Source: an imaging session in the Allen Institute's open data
# A patch of visual cortex that follows the legs and the eye more than the task

Thirty-nine minutes into an hour of watching pictures for water, a mouse gave up. It stopped running, its pupil narrowed, and it let every remaining reward go by. In the upper layers of its primary visual cortex, responses to the pictures fell by a third, and two of the strongest cells went almost silent.

This looks like attention being withdrawn, but two accidents of the session suggest otherwise. The mouse later ran again without returning to the task, and the responses came back to near their working size. And one of the silent cells turned out to need both running and a particular position of the eye, which the resting mouse seldom held. What emerges is a circuit in which a few selective neurons report the picture whether or not the animal acts on it. Running, with the arousal it brings, sets how strongly they respond, and small shifts of gaze help decide which of them take part.

## The circuit and the experiment

Excitatory neurons in layer 2/3 of primary visual cortex combine input from layer 4 and from their neighbours, and send the result to higher visual areas. Each looks at a small part of the scene. Local inhibitory cells keep most of them quiet most of the time, and also relay signals about movement and arousal.

Here 130 excitatory cells, 175 micrometres deep in a four-month-old male mouse, were imaged 31 times a second with the calcium indicator GCaMP6f. A response is the percentage by which a cell brightens, a rough guide to its firing. Some of the "cells" look like dendrites crossing the imaged plane, and may belong to deeper neurons. Stray light from the screen was subtracted along with the glow of the surrounding tissue.

The mouse was head-fixed on a running disc. A natural photograph flashed for a quarter of a second, followed by half a second of grey, over and over. When it changed to another of eight photographs, a lick earned water; licking too early postponed the change. Occasionally a flash was omitted. The mouse had trained on other pictures and had met these in four earlier sessions, so they were neither new nor long familiar. Five minutes of grey screen came before and after the task, and a short repeated film came last.

While working, the mouse ran at 32 cm/s on average, often licked early, reported 99 of 137 changes (72%), and licked on 5 of 18 sham changes. After quitting it reported none of 108, despite a few bursts of mistimed licking. Every measurement below comes from this one patch on this one day.

## A few cells carry each picture

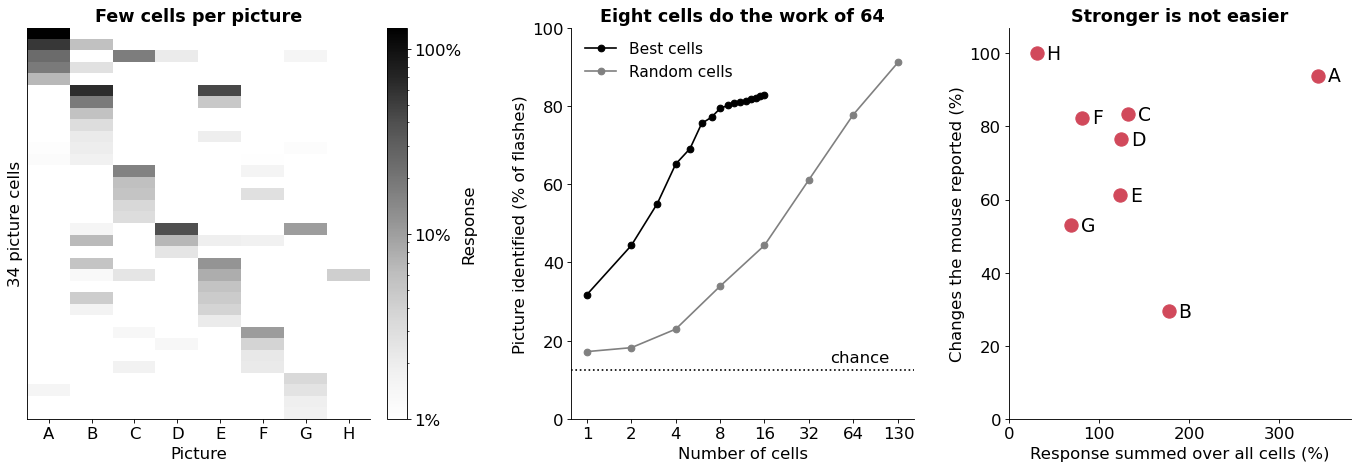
Only 34 of the 130 cells (26%) responded dependably while a picture was on the screen. These "picture cells" were choosy: 21 responded to one picture, 12 to two and one to three. Their strengths were very unequal. The median cell brightened by 5% for its best picture and the strongest by 125%, and five cells supplied over half of the summed response of the whole population. The ten strongest were fast, typically reaching half their peak about 100 ms after the picture appeared.

The strongest cell was an almost perfect detector. It answered 397 of the 399 flashes of its picture while the mouse worked, and ignored the other seven pictures. The pictures, lettered here from A to H by the total response they evoked, were also served unequally. Picture B recruited 13 cells and picture H just one.

A linear readout, tested on flashes it had not been trained on, named the picture from a single flash 91% of the time in the working mouse, against 12.5% by chance. Eight well-chosen cells reached 79%. Eight random cells reached 34%, and it took 64 random cells to match the chosen eight. The strong cells were not indispensable, though: with the ten strongest removed, the many faint responses of the rest still gave 78%.

Other work has found that natural images can be read from a small number of highly responsive neurons (Yoshida and Ohki, 2020), and that responsive cells are scarcest near the top of layer 2/3 (O'Herron and colleagues, 2020). The likely mechanism is a high firing threshold under steady inhibition, which only a close match between picture and receptive field can overcome. If so, the strong cells are not a special class, merely well matched to these eight pictures. The film supports this. It drove 23 cells repeatably, 14 of which had no dependable response to the photographs, while nine of the ten strongest picture cells did not follow it.

## The patch registers the changes that the mouse misses

When the working mouse missed a change, these cells had usually seen it. They identified the new picture on 96 of 99 hits and on 35 of 38 misses, eight of which were licks that came just too late. The shift in their activity from one flash to the next marked missed changes as clearly as reported ones, scoring 0.95 and 0.93 on a scale where 0.5 is chance and 1 is perfect.

How hard a picture drove the patch did not predict how easy it was (right panel above). The mouse reported 15 of 16 changes to A, the strongest, but also all 17 changes to H, which barely stirred these cells. It reported only 5 of 17 changes to B, which evoked nearly six times as much activity as H and which the cells identified every time. Yet it reported all 18 changes away from B.

Responses to a change were about a fifth larger on hits than on misses, but the 95% interval ran from 8% smaller to 55% larger. For a given picture, the pattern of activity predicted the mouse's choice no better than chance.

Lopsided errors, in which a change is easier in one direction than the other, are known in this task (Hu and colleagues, 2021). This patch sees only a small part of the screen, and the decision presumably draws on much more. A plausible guess is that the mouse relied on a coarse feature of the pictures, and that its misses arose where visual signals are pooled and turned into action.

## Running restores responses without the task

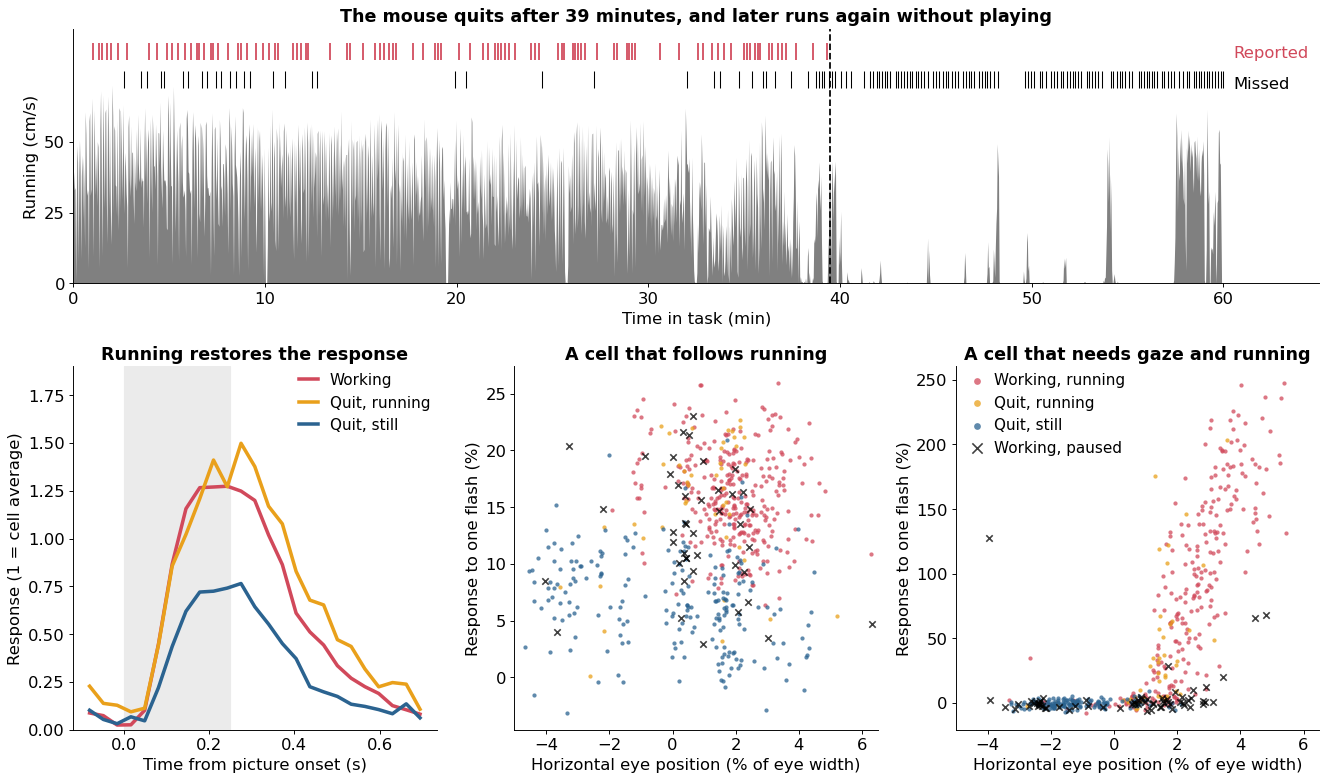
Once the mouse had quit and was sitting still, its pupil was 17% narrower, and the picture cells responded at 67% of their working level (95% interval 59–80%). Nineteen of the 34 weakened significantly and three strengthened. The readout of the picture fell from 91% to 71%, and retraining it on the still period barely helped, so the cells really carried less information.

In scattered bouts totalling three and a half minutes, the mouse then ran again, with a wide pupil but almost no licking. The 27 cells whose best picture appeared during those bouts responded at 103% of their working level, and 23 of them responded more than in stillness. Compared only with running during work, at the same stage of repetition, the figure was 90% (70–113%). The readout returned to 92%. Because most of this running came at the very end of the hour, fading dye, slow drift of focus and growing familiarity cannot account for the earlier fall. Nor did the cells need the mouse to be seeking water, although a moderate effect of engagement could hide within that interval.

Running is well known to amplify visual responses in this layer. One account has it exciting VIP interneurons, which inhibit somatostatin interneurons and so release the excitatory cells. That account is incomplete, since somatostatin cells can themselves become more active with running when there is something to see (Pakan and colleagues, 2016; Dipoppa and colleagues, 2018). No inhibitory cells were recorded here, and running cannot be separated from the arousal that came with it.

## Small shifts of gaze switch cells on and off

The head was fixed, but the eye was not. In nine of the 34 picture cells, eye position predicted more than a fifth of the flash-to-flash variation in response while the mouse worked, and in four it predicted 58–68%. Running speed and pupil size together passed the one-fifth mark in only one cell, though the working mouse was admittedly aroused nearly all the time.

The clearest case, at the lower right of the figure above, is one of the cells that fell silent. With the mouse running briskly throughout, its response to the same picture rose from 3% to 157% as the pupil crossed a zone only 2% of the eye's width across, probably a few degrees of gaze. When the mouse sat still, its eye was on the unfavourable side for 147 of the 155 flashes of that picture. But the right gaze was not enough. On 32 flashes when the eye was well placed and the mouse had stopped, mostly in pauses during work, the cell gave only 14%, against 97% at the same eye positions during running.

Five of the nine cells preferred the eye on one side and four on the other, which a general change in arousal would not produce. Measured brain movement and slow drift predicted their responses much less well. The probable mechanism is plain geometry: a small rotation slides an edge in the photograph into or out of a receptive field, and a steep threshold turns that into a large change in firing. Much of what looks like unreliability in these cells is probably a faithful response to a slightly different image on the retina.

Gaze does not explain away the effect of running. The cell in the lower middle panel responded more in the running mouse across the range of eye positions, and over a shared range of horizontal positions the picture cells still dropped to 64% in stillness. Among the ten strongest cells, allowing for gaze shrank the loss only from 47% to 38%. Behavioural state seems to reach this circuit mainly from inside the brain, and for some cells also through the position of the eye.

## Repetition wears responses down, and drinking briefly quiets most cells

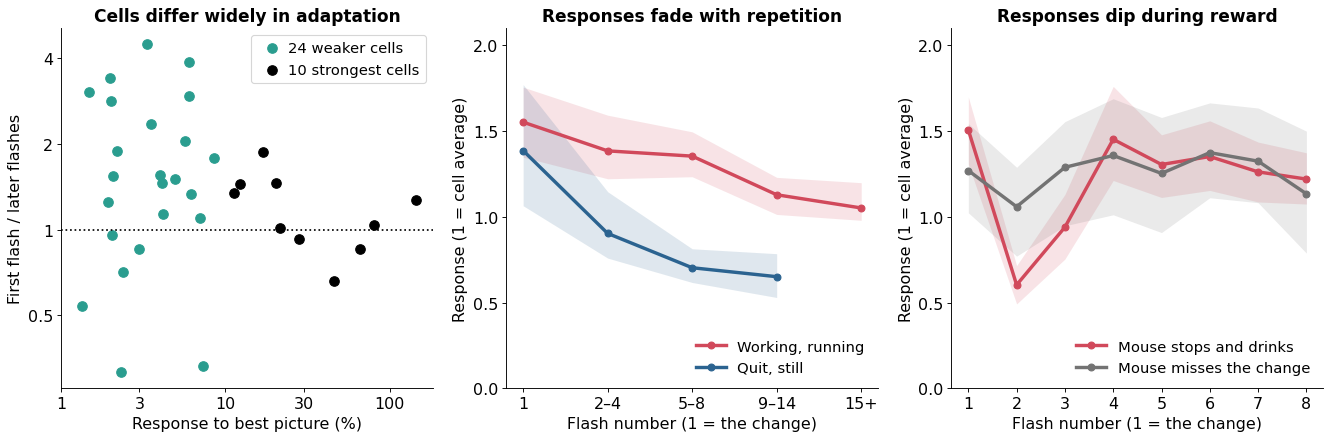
A picture evoked 1.5 times as much response when it first appeared as it did from its fifth flash onward. The ratio was 1.14 in the ten strongest cells and 1.66 in the 24 weaker ones, but cells varied so widely that this gap could be chance. Eight weak cells lost more than half their response, while several others did not adapt at all. In the running mouse the decline was slow, and strong cells shared in it. Both groups lost about a fifth between the fifth to eighth flashes and those from the fifteenth on, perhaps partly because the mouse was by then running more slowly.

The ratio was 2.2 in the still mouse, against 1.4 during work, so the preference for change needs neither reward nor licking. Most of that difference, however, came from three weak cells that answered changes far more strongly in stillness. In the median cell, stillness roughly halved the response to changes and repeats alike.

The outcome of a trial also shaped the next response. After a hit, the mouse braked from about 36 to 3 cm/s to drink, and the next flash evoked only 57% of the usual response to a repeat. After a miss it evoked 93%. The cells recovered by the fourth flash, about two seconds after the change, as the mouse set off again. Allowing for eye position left the dip in place, and quiet cells changed their resting brightness by less than 2%, which argues against a shift of focus. Pausing without licking cut responses to 63%, whereas licking on the run left them at 98%. What looks like abrupt adaptation in the working mouse is probably in large part the running effect, switching off and on within seconds.

The slower decline fits synapses that weaken with use, a mechanism proposed as the short-term memory for this task (Hu and colleagues, 2021). One omitted flash restored part of the loss, the next response being about 120% of normal (106–139%), which suggests that recovery is under way within a second or so. As a guess, the cells that adapt most sit just above threshold, where a small loss of input matters greatly.

## Other cells speak in the gaps

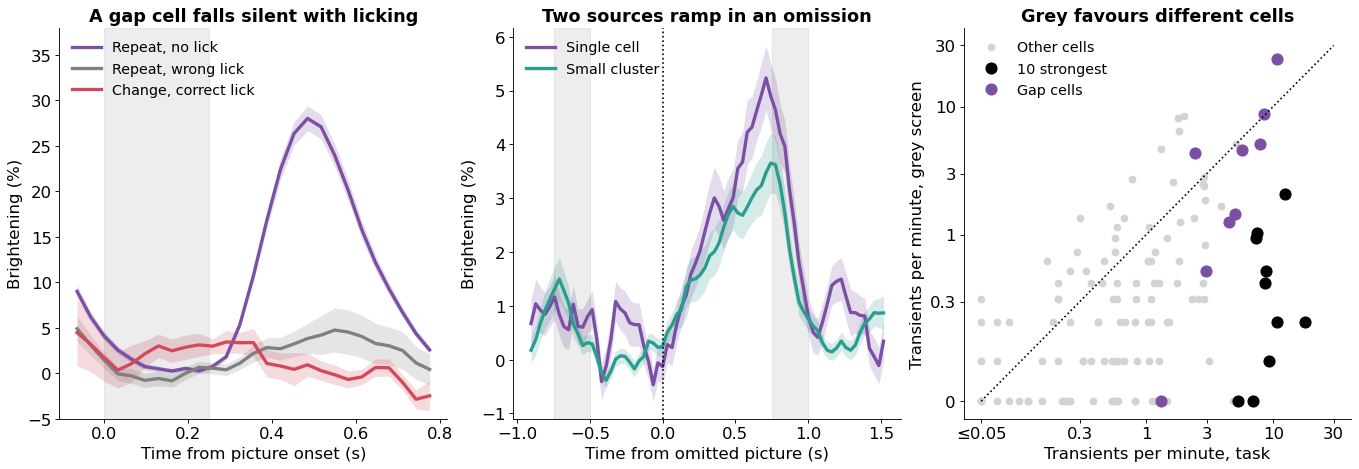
Nine further cells responded after the picture had gone, peaking 0.1 to 0.35 seconds into the grey interval. These "gap cells" were selective too, each following one to three pictures. Three of them followed H, the picture that the patch almost ignored while it was on the screen. Most gave little or nothing when their picture was omitted, so they were responding to its disappearance and not keeping time.

Their activity could pass for a memory that bridges the gap, and it was strikingly weak just after a change. But most of them were also suppressed whenever the mouse slowed to lick. On wrong licks, with no change of picture at all, seven of the nine lost 64% or more of their response, while two responded more. Stopping seems to be enough, because in the still mouse the three strongest were nearly silent after changes and repeats alike. The simplest reading is that these cells rebound from inhibition by particular pictures, or respond to the local change in brightness when grey returns, and that most need the extra drive of running to fire. The three strongest look like dendrites, so this may partly be a signal from deeper neurons.

Omissions themselves drew almost nothing from the picture cells. Only two sources responded: one gap cell, and a cluster of four neighbouring profiles that probably belong to a single neuron. Their average activity climbed through the missing flash and collapsed when the next picture arrived, although each produced a clear burst on only about 15% of omissions. VIP interneurons are known to ramp in this way among familiar pictures (Garrett and colleagues, 2020). Both sources here were among the most active on a plain grey screen, so release from suppression by the pictures could explain the ramp without any expectation.

## A grey screen favours different cells

With nothing to look at, the patch was very quiet. The median cell produced about one detectable calcium transient every four minutes. The ten strongest picture cells were no exception, falling from a median of 8.7 transients a minute in the task to 0.3 on grey. They were nearly silent even in the opening grey period, when the mouse ran 96% of the time. Running therefore amplifies their visual input but does not drive them on its own.

The gap cells divided. Four fell to about a third of their task rate or less, but the rest stayed busy, and the group supplied about a third of all the activity on the grey screen. For the busy ones, the gaps between pictures and the long blank may be much the same condition.

Spontaneous and evoked activity did have something in common. Across the whole population, cells that were busier in the task tended to be busier on grey (rank correlation 0.47), which may reflect excitability or simply how visible each cell was. But cells that preferred the same picture were no more likely to be active together on grey than cells that preferred different ones; both correlations were 0.004. There was thus no sign that the circuit rehearsed the pictures, though with so few transients weak coupling could have been missed. The groups of cells that represented the pictures seem to have been brought together by the input, and depended from moment to moment on the picture, the position of the eye and whether the animal was running.

